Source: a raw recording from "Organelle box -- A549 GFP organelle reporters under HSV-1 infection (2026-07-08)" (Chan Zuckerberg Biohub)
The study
Live A549 human lung adenocarcinoma cells, each well carrying one GFP-tagged organelle marker, were left uninfected or infected with mCherry-tagged herpes simplex virus 1 at MOI 3 and filmed on a spinning-disk confocal. The collection pairs organelle, label-free, nuclear and virus signals over time. With this marker there are 18 uninfected and 32 infected fields.

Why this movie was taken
It is one uninfected control field (well A1), to compare with infected wells; it was not chosen for what it shows. Top left: GFP-SEC61B, marking endoplasmic reticulum, as a maximum projection that may not span the cells' whole depth. Top right: label-free phase, one plane. Bottom left: the virus's mCherry channel, one plane; no virus was added here. Bottom right: Hoechst (DNA), one plane. There are only 7 frames, at 0, 3, 6, 9, 12, 15 and 18 h after virus was added to the infected wells, so cells can move, divide or detach unseen between frames. Scale 0.351 µm per pixel. Fluorescence is reduced in size, with fixed contrast and gamma 0.7; the brightest parts can saturate. Bleaching, drift and focus are uncorrected.

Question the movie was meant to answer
Without virus, what happens over 18 h to the ER marker, cell shape and number, and nuclei, and is there any signal in the mCherry channel?

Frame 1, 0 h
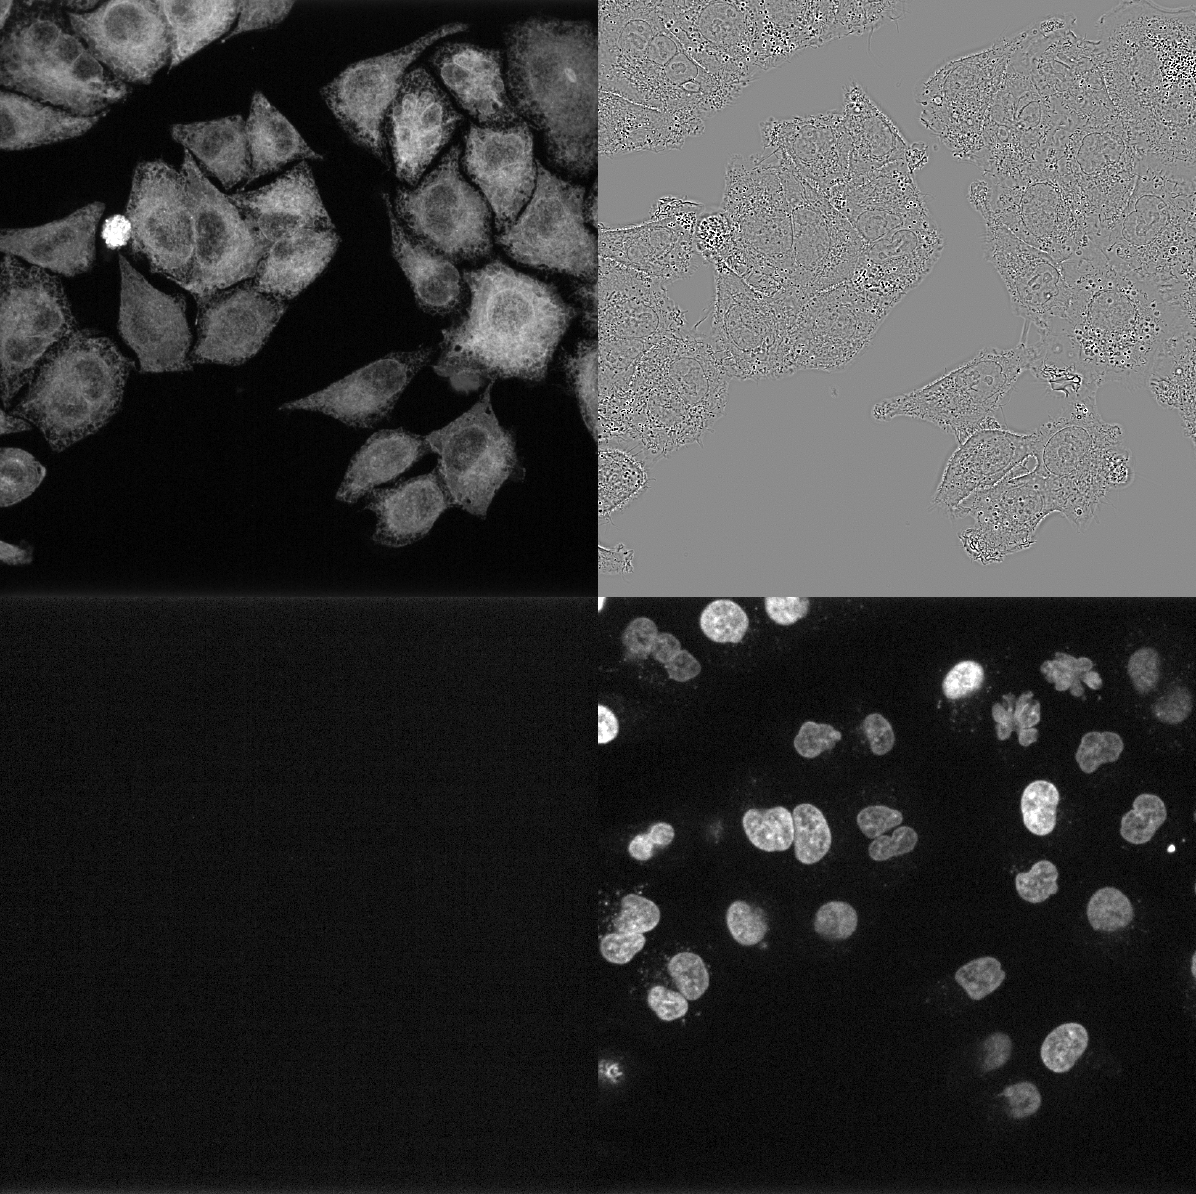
These A549 cells are lung epithelial tumour cells growing as adherent islands with free substrate between them. SEC61B is a subunit of the ER translocon, through which new secretory and membrane proteins enter the ER, so its GFP tag outlines the ER and the continuous nuclear envelope. HSV-1 draws on these same membranes, making glycoproteins in the ER and leaving the nucleus through the envelope; this uninfected well shows what the cells do without that demand.

At the start most cells are spread and apparently healthy. Their ER is dense around the nucleus, where some cells show an envelope rim, and thins into a lacy network toward the edge. Marker level varies between neighbours, probably reflecting expression and cell thickness. Nuclei are mostly smooth ovals, but several are notched or paired, and two near the upper right are split into petal-like lobes. Abnormal nuclei therefore exist without virus, probably from earlier faulty divisions. A rounded cell at the left edge has condensed, spiky DNA, suggesting mitosis, though early death is possible. A compact, granular, intensely SEC61B-bright body beside the central island, with only faint Hoechst in this plane, is probably a dying cell or its remnant. The mCherry channel shows no cellular signal, as expected.

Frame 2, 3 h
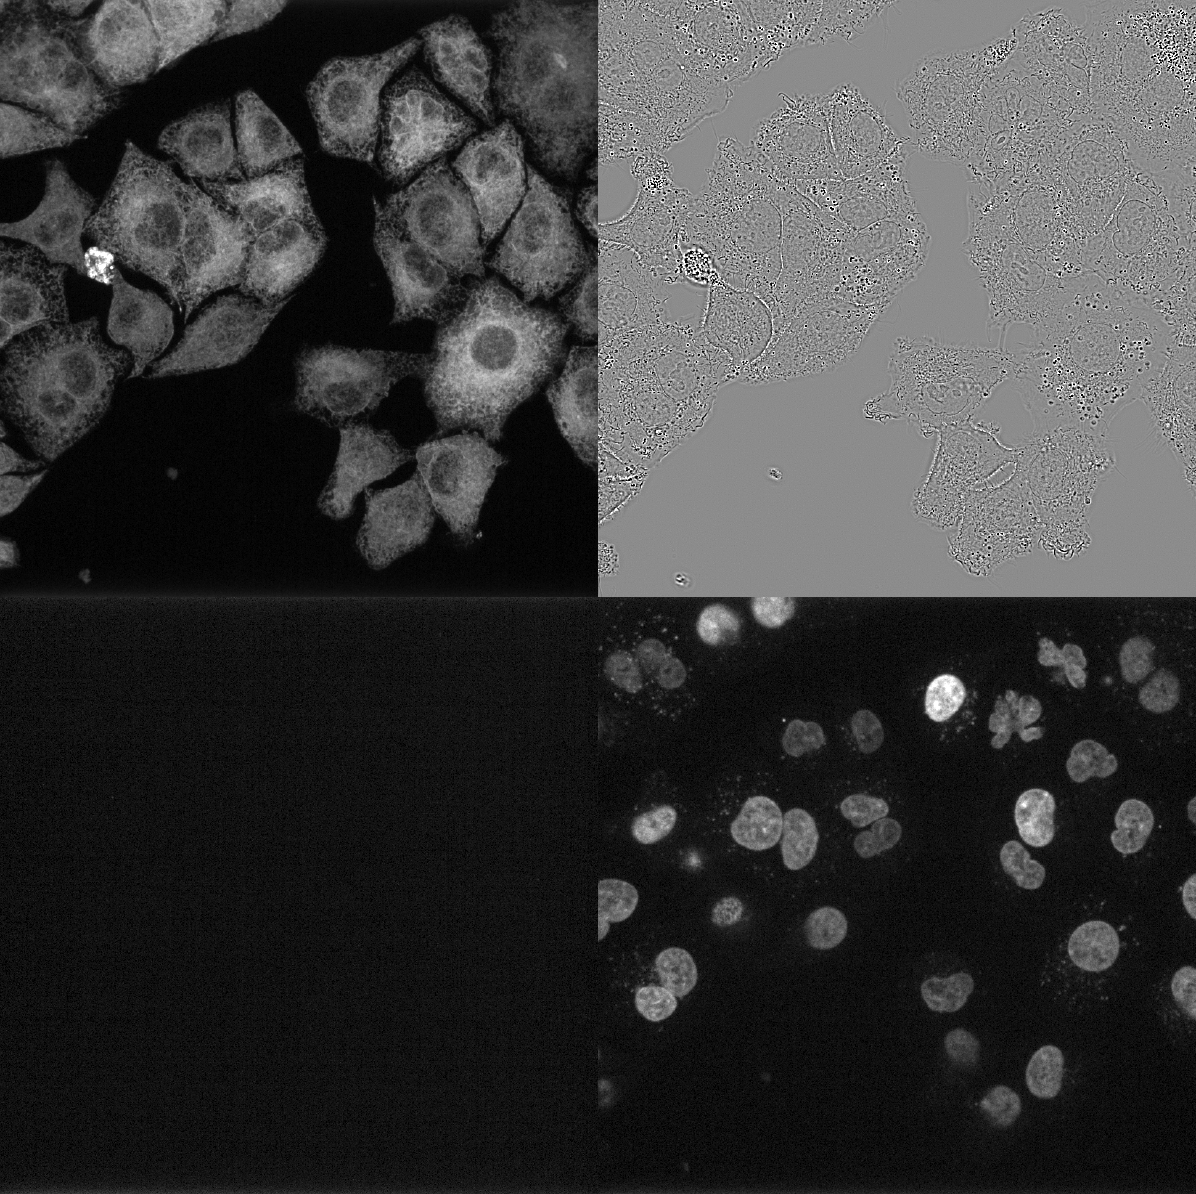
The uninfected cells keep remodelling their edges and contacts while their ER stays continuous. The elongated cell beside the lower trio has replaced its thin trailing tip with a broader margin, and the marker-bright cell above it looks more spread, its reticular ER ringing a clearer nucleus. This is ordinary epithelial motility, probably driven by actin-based protrusion and changing adhesions.

One cell at the lower left of the central island has contracted and rounded, with a strong phase edge; its nucleus is smaller in this plane, with coarse, granular DNA. This probably marks chromosome condensation and rounding into mitosis, though early death is possible. The earlier candidate at the left edge has been replaced by two flattened cells meeting along a sharp border, so it probably divided and re-spread, although only one faint nucleus is in view.

The multilobed nuclei persist, favouring stable interphase abnormalities over acute fragmentation. More Hoechst puncta surround several nuclei, probably dye in lysosomes or labelled mitochondrial DNA. The SEC61B-bright body persists as a clumped remnant, and mCherry remains empty.

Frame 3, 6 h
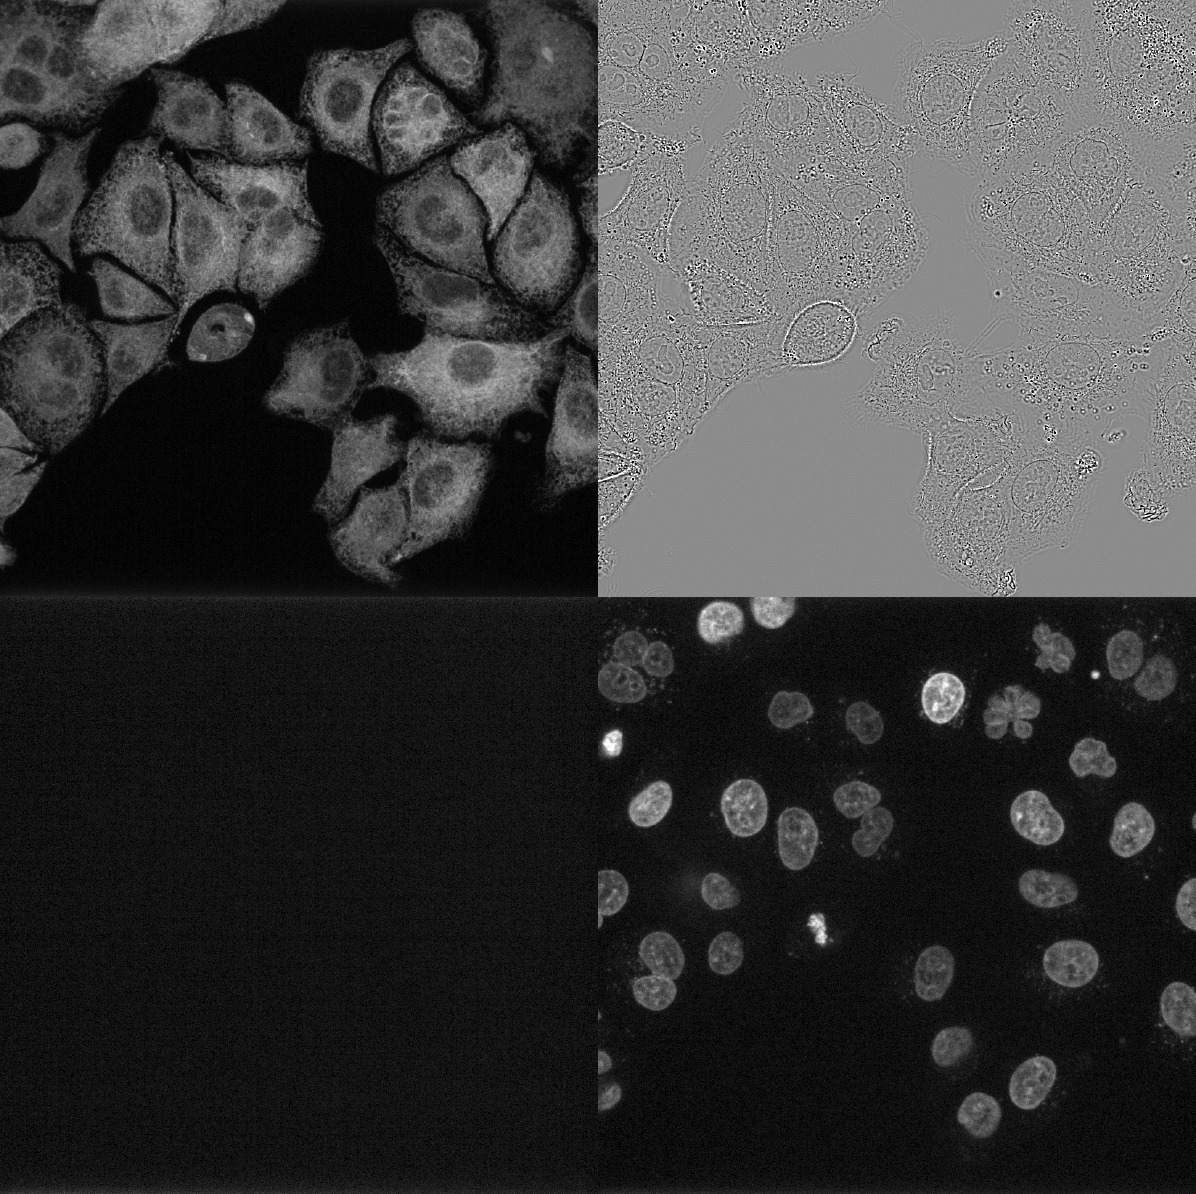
The uninfected cells are cycling. The cell that rounded up at 3 h has been replaced by two smaller, flattened cells with similar-sized, smooth nuclei, so it probably divided and its daughters re-spread unseen between frames; this argues against the early-death alternative.

The spread cell along the island's lower margin has now rounded up, with its DNA condensed into a compact, irregular plate-like mass, probably prometaphase or metaphase. Its SEC61B no longer shows a nuclear rim. The ER is excluded from the chromosomes and lies around them, with bright patches at opposite ends of the cell, perhaps stacked membrane. In other dividing cells, the nuclear envelope likewise merges into the ER. A second rounded cell with condensed DNA at the left edge may also be mitotic.

Elsewhere, the marker-bright cell has elongated, and the notched nucleus above it looks oval as its cell spreads. Petal-like nuclei persist, SEC61B outlining their lobes. The bright remnant is gone, detached or cleared unseen. mCherry remains empty.

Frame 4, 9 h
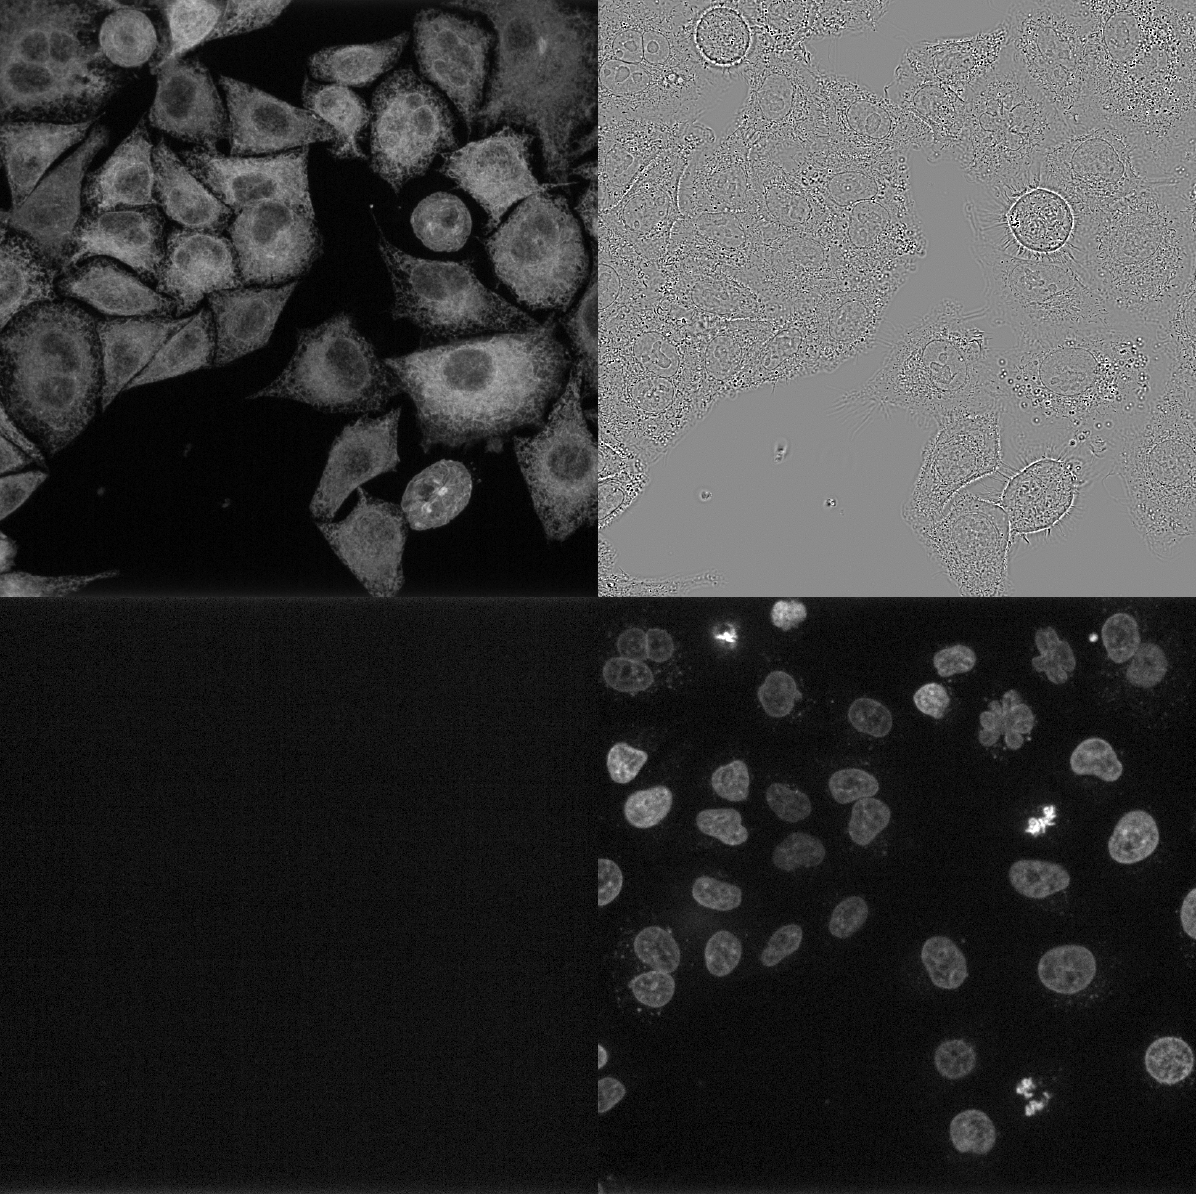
The uninfected cells went through a burst of division. The plate-stage cell at the central island's margin has been replaced by two flattened daughters, confirming mitosis. Two large cells above it have probably each given two smaller ones, as four nuclei now lie where two were, and the cell with the bright nucleus left of the petal-like nuclei has probably divided too. These daughters already have reticular ER, some with a SEC61B rim, so their envelopes have re-formed. The left-edge cell with condensed DNA has flattened around a smooth nucleus, but no sister is in view.

Three more cells are rounded with condensed DNA. The one at the right is the large cell above the formerly notched nucleus; the cell with that nucleus stays spread and in interphase. Fine retraction fibres keep two of the rounded cells anchored, and in other epithelial cells such fibres guide re-spreading (PMC7614879). In the lower one, DNA lies in two main clumps about 8 µm apart plus a small one, while SEC61B forms bright patches and strands, perhaps early chromosome congression, early anaphase or a multipolar spindle; one plane cannot decide.

Petal-like nuclei persist undivided, and mCherry stays empty.

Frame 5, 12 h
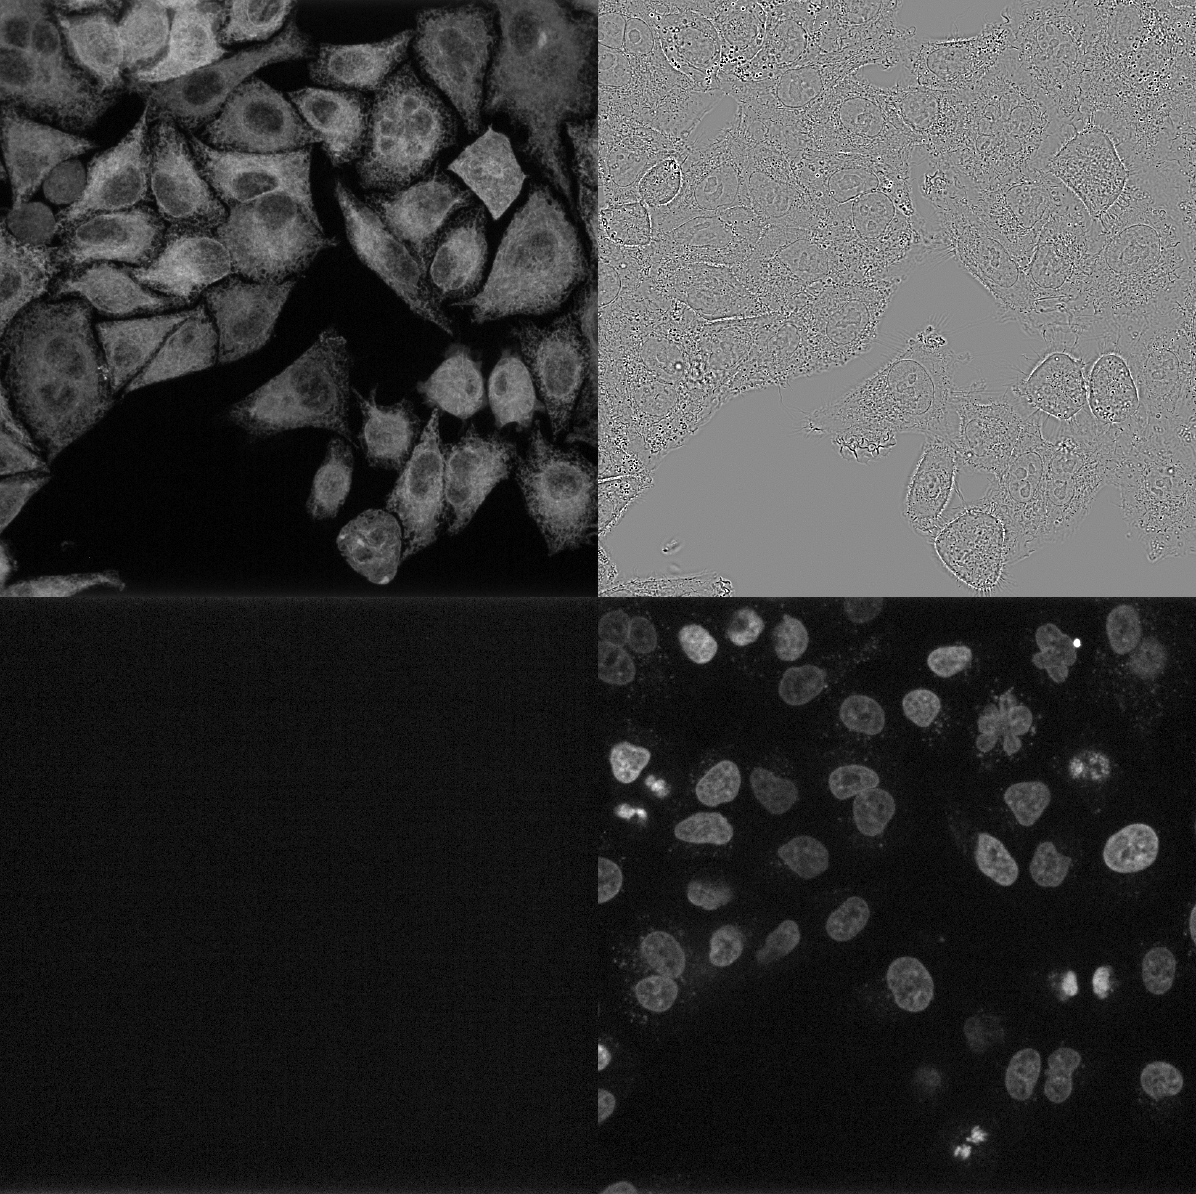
The uninfected cells are still dividing. All three cells rounded at 9 h have probably completed mitosis, each replaced by two re-spread cells. The formerly notched nucleus sits in an elongated, undivided cell beside the right-hand pair. The lower rounded cell apparently gave two daughters, weakening the multipolar reading, though one daughter nucleus is constricted, perhaps from imperfect segregation. Below the central gap, another spread cell appears to have become two small cells, and its neighbour has rounded, with DNA in two clumps about 7 µm apart and SEC61B in bright patches between and beyond them; positions alone support these matches.

The large marker-bright cell has cleaved into a bright pair, and a dim left-edge cell into a dim pair. Both pairs have compact DNA, suggesting telophase, and the bright pair's ER already fills the cytoplasm around small nuclei. Whether the bright pair has finally separated cannot be told, since daughters can stay joined by a thin bridge until abscission. Each pair stays bright or dim like its mother, as expected if ER is shared fairly evenly. An angular cell at right is retracting while its DNA coarsens and its nuclear outline fades, probably entering mitosis.

Petal-like nuclei persist undivided; mCherry stays empty.

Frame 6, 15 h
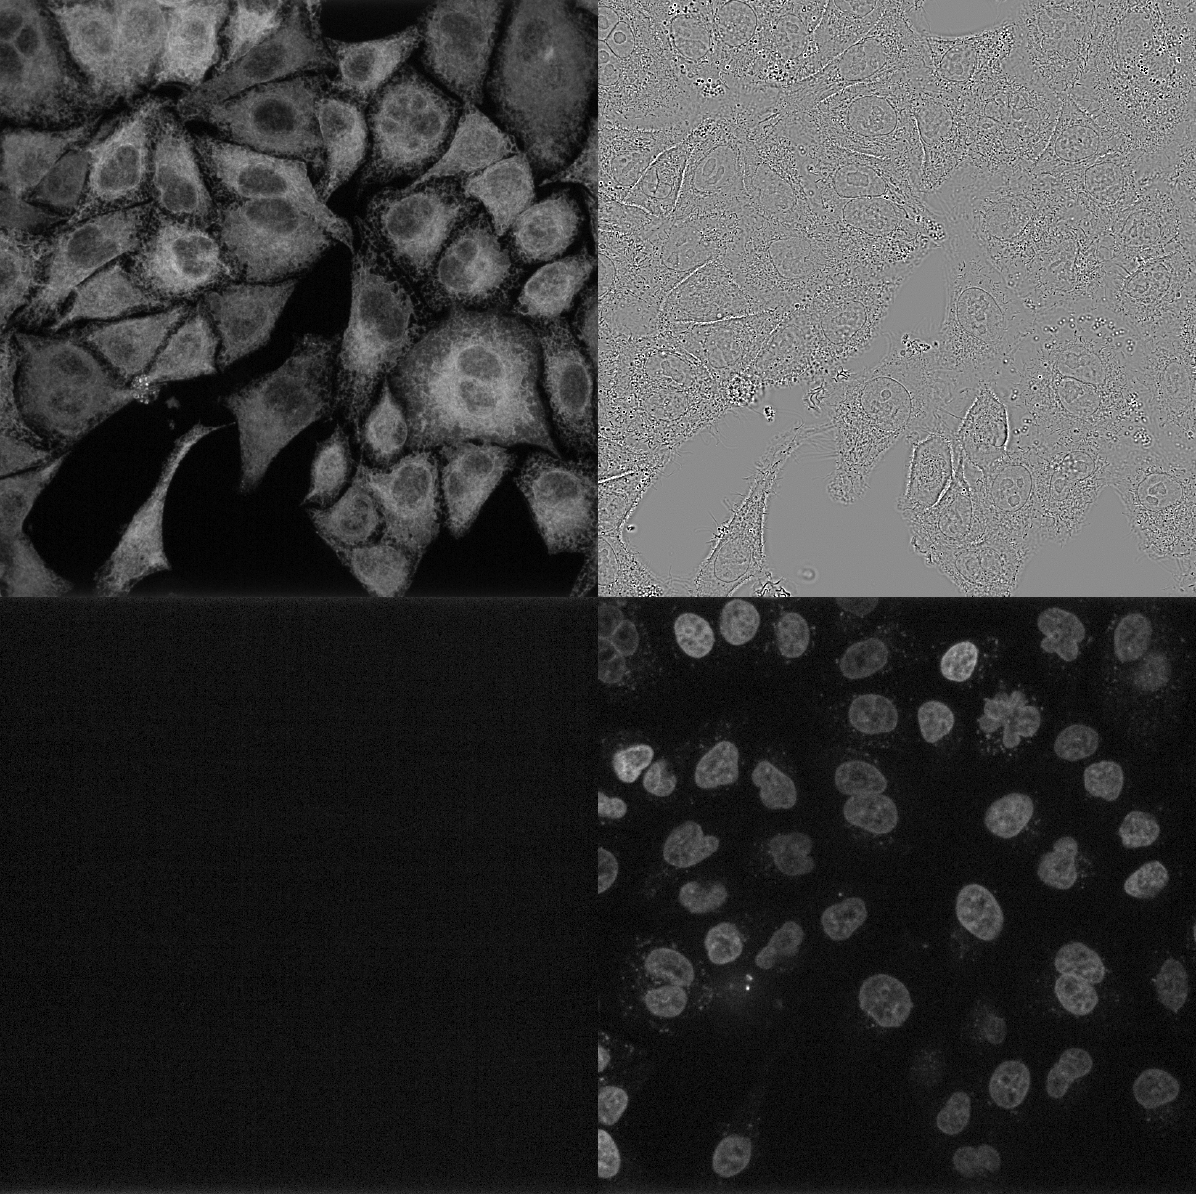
The uninfected cells finish several divisions, but one division seems to have reversed. The bright pair that looked like telophase at 12 h is now one large, flat cell with two adjacent nuclei inside a continuous SEC61B network. Its furrow probably regressed before abscission, leaving a binucleate, likely tetraploid cell; later fusion is less likely. Such failures could produce the abnormal nuclei already present here.

The angular cell that was retracting has given two re-spread daughters, confirming mitotic entry, and the large cell beside it has probably divided too. The rounded cell with clumped DNA has also yielded two cells, one with a bilobed nucleus, while the dim left-edge pair has spread. No clearly mitotic cell remains.

An elongated cell has moved into the lower free space and others have narrowed the central gap, probably by protrusion and adhesion. Beside the binucleate cell at lower left, SEC61B-bright fragments with a few Hoechst points have gathered at the free edge, probably cell debris. One petal-like nucleus is now smoother, with fewer lobes, while its neighbour stays petal-like; mCherry stays empty.

